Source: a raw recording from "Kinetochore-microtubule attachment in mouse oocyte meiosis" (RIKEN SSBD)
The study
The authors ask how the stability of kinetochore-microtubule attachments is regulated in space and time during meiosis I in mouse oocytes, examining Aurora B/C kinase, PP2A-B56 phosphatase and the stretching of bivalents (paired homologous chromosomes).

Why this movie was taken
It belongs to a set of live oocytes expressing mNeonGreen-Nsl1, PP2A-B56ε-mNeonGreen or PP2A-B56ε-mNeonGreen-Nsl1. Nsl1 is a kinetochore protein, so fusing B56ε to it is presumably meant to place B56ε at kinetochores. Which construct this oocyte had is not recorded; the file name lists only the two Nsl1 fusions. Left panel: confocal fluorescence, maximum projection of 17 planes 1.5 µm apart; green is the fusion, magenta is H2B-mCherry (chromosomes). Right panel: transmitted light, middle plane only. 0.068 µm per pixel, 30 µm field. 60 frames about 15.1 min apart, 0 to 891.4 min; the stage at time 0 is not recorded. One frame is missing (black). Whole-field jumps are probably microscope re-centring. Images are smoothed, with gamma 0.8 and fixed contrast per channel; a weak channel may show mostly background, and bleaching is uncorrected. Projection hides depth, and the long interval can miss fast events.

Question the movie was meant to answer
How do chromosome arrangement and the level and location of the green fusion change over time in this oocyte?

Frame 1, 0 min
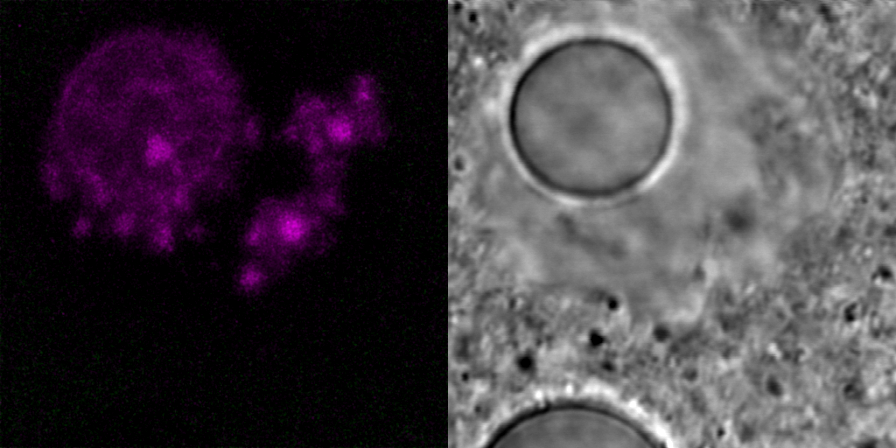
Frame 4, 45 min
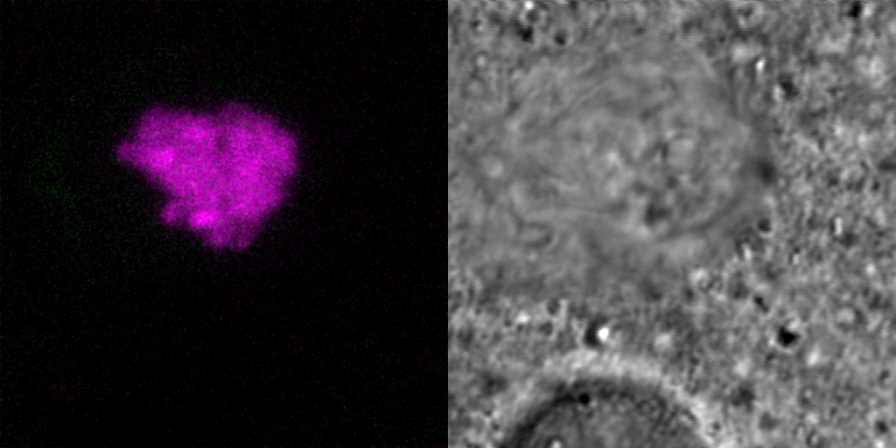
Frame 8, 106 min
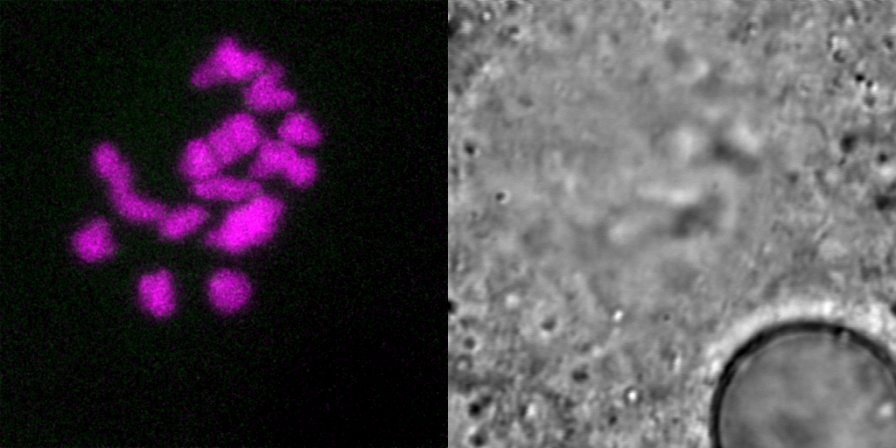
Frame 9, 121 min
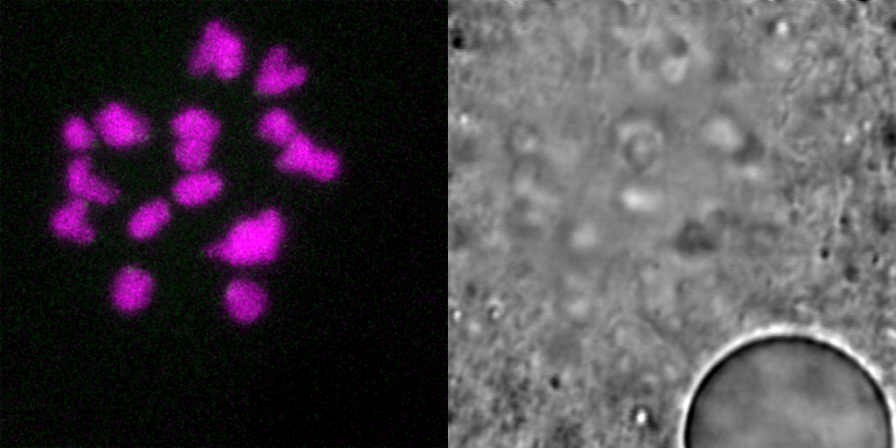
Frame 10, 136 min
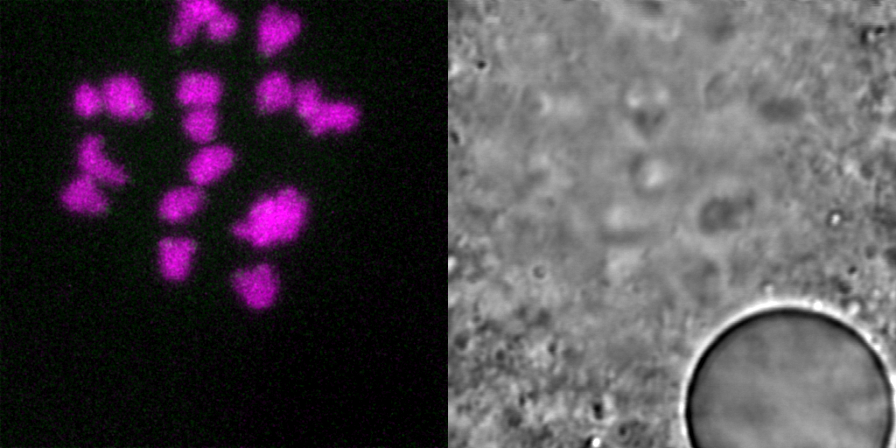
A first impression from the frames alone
Fusion is kept out of the intact nucleus and loads onto kinetochores over about five hours. The frames show a nucleus free of the fusion at 0-15 min, faint spots from 91-106 min, and spots about four times stronger by 378 min while H2B dims. The notes say three siblings already carry nuclear spots. An Nsl1-anchored protein would be expected to occupy kinetochores early, so the background's two Nsl1 constructs fit poorly unless expression was low or mRNA was still being translated. Inference: this may be B56ε without Nsl1, following recruitment sites that accumulate during meiosis I, as known for BubR1 and PP2A-B56.

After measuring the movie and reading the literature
Phosphatase subunit loads gradually onto oocyte chromosome attachment sites
In one mouse egg cell, a green-tagged protein that behaves like the phosphatase subunit B56ε was kept out of the nucleus and then built up over about five hours where chromosomes attach to the spindle, which the source paper's abstract already states for this phosphatase.

What could not be tested comes first. The construct is unrecorded, no second oocyte of this type was available, and nothing here tests BubR1 or Cdk1. The claim is about one oocyte.

In that oocyte the observation holds. While the nucleus is intact it is darker in green than its surround, and no spots stand out. Simulated spots at a quarter of metaphase strength were found 36 of 36 times, but at an eighth only 3-13 of 36, so weak nuclear spots remain possible. The same measure finds clear nuclear peaks in 3 of 3 siblings. After breakdown, faint kinetochore dots appear at 91-106 min and clear pairs by 136 min. They brighten 2.8-fold from frames 9-11 to 18-20 and 3.7-fold to frames 25-27, while H2B dims.

Is this recruitment or more protein? Over frames 10-26 the cytoplasm rises about 1.6- to 1.9-fold against 3.6-fold for dots. That favours recruitment, but black level is clipped early, background jumps between frames (frame 12, all four movies), and from frames 4-6 cytoplasm rises 2- to 2.8-fold. Siblings' dots also brighten, 1.2- to 1.7-fold. So the excess special to this oocyte is about twofold. Maximum projection adds haze and raises background, and bivalent spreading separates dots; these may feed the shared part of the rise but do not explain dots growing as H2B dims.

The construct is inferred by comparison. L8 has green nuclear chromatin and keeps its dots after anaphase, as mNeonGreen-Nsl1 should. L19 and L21 have nuclear dots, keep some, light up the midzone and divide early with stray chromosomes, as B56ε-Nsl1 might. The main oocyte lights up the midzone, nearly loses its dots (37 to 7) and divides with aligned bivalents at the same frame as L8. That points to B56ε alone, about 85%. Against a clean sorting, a small bright object enters L8's field at frames 36-38 and could be a midzone remnant, and the file name omits B56ε alone, though the record lists it.

None of this is new. The source abstract says PP2A-B56 is progressively recruited to kinetochores; the nearest paper opened, PMC7072534, repeats it and notes that the timer is unproven. I did not see the paper's text or figures. The move to the midzone at anaphase is a small separate lead, already described for B56 in C. elegans oocytes.

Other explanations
R1. Expression from mRNA explains all the rise (about 20%). For: spots rise in 3 of 3 siblings; cytoplasm rises 2-2.8x from f4-6 to f26. Against: over f10-26 cytoplasm rises 1.6-1.9x while spots rise 3.6x; depends on the offset. Very likely a partial contributor.
R2. Low mNeonGreen-Nsl1 (about 4%). Against: dark nucleus where L8 has peaks as strong as at metaphase (79); dots lost and a large midzone at anaphase. The L8 edge object weakens the midzone argument.
R3. Low B56ε-Nsl1 (about 10%). For: same midzone pool. Against: L19 and L21 nuclear peaks at f1 are about 40% of their metaphase level, and 25% would have been found in main 36 of 36 times (inference from simulation); dots fall further at anaphase; later anaphase, no stray chromosomes. Low dose could soften these.
R4. Optics, focus, bivalent spreading, bleaching as full cause (under 5%): H2B dims while green rises; null peak level stays near 5-6. May explain the rise common to all four.
R5. H2B bleed-through: possible for diffuse green at f4-6 only.

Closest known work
Nearest opened: PMC7072534 (opened), review of PP2A-B56 in mouse oocyte meiosis I: phosphorylated BubR1 and PP2A-B56 accumulate at kinetochores in metaphase I, citing Yoshida 2015, and the Cdk1/Plk1 timer is not proven. Same phenomenon; nothing left as new for the listed finding.
Source, Yoshida et al. 2015 (no PMC id; abstract only): same system and claim.
PMC7363986 (opened): mouse oocytes; places stabilisation via CDK1-BubR1-PP2A at 4-6 h after nuclear breakdown, consistent with the late level here. Differs: vitrified oocytes.
PMC7787666 (opened): C. elegans oocytes; B56 at midbivalent and kinetochores in metaphase I, PPTR-1 exclusively on the central spindle in anaphase. Same switch as after f30; other species, BUB-1 recruitment.
PMC6398977 (abstract only): B56 isoforms split between centromere and kinetochore in mitotic cells.
PMC3816256 (abstract only): Sgol2-PP2A in mouse meiosis I.

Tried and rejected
Raw percentile brightness: inflated by crowding and background jumps. Threshold spot counts: early haze gives high counts. Plain cytoplasm means: up to 90% of pixels clipped, replaced by a censored-normal estimate. Single-frame ratios: replaced by window averages with 20, 30 or 40 spots, which lowered the f26 figure little. 'No nuclear spots' without a limit: replaced by an injection test. 'L8 lacks a midzone': narrowed after the edge object was seen. Absolute brightness between movies: not comparable. Searches for the source text failed.

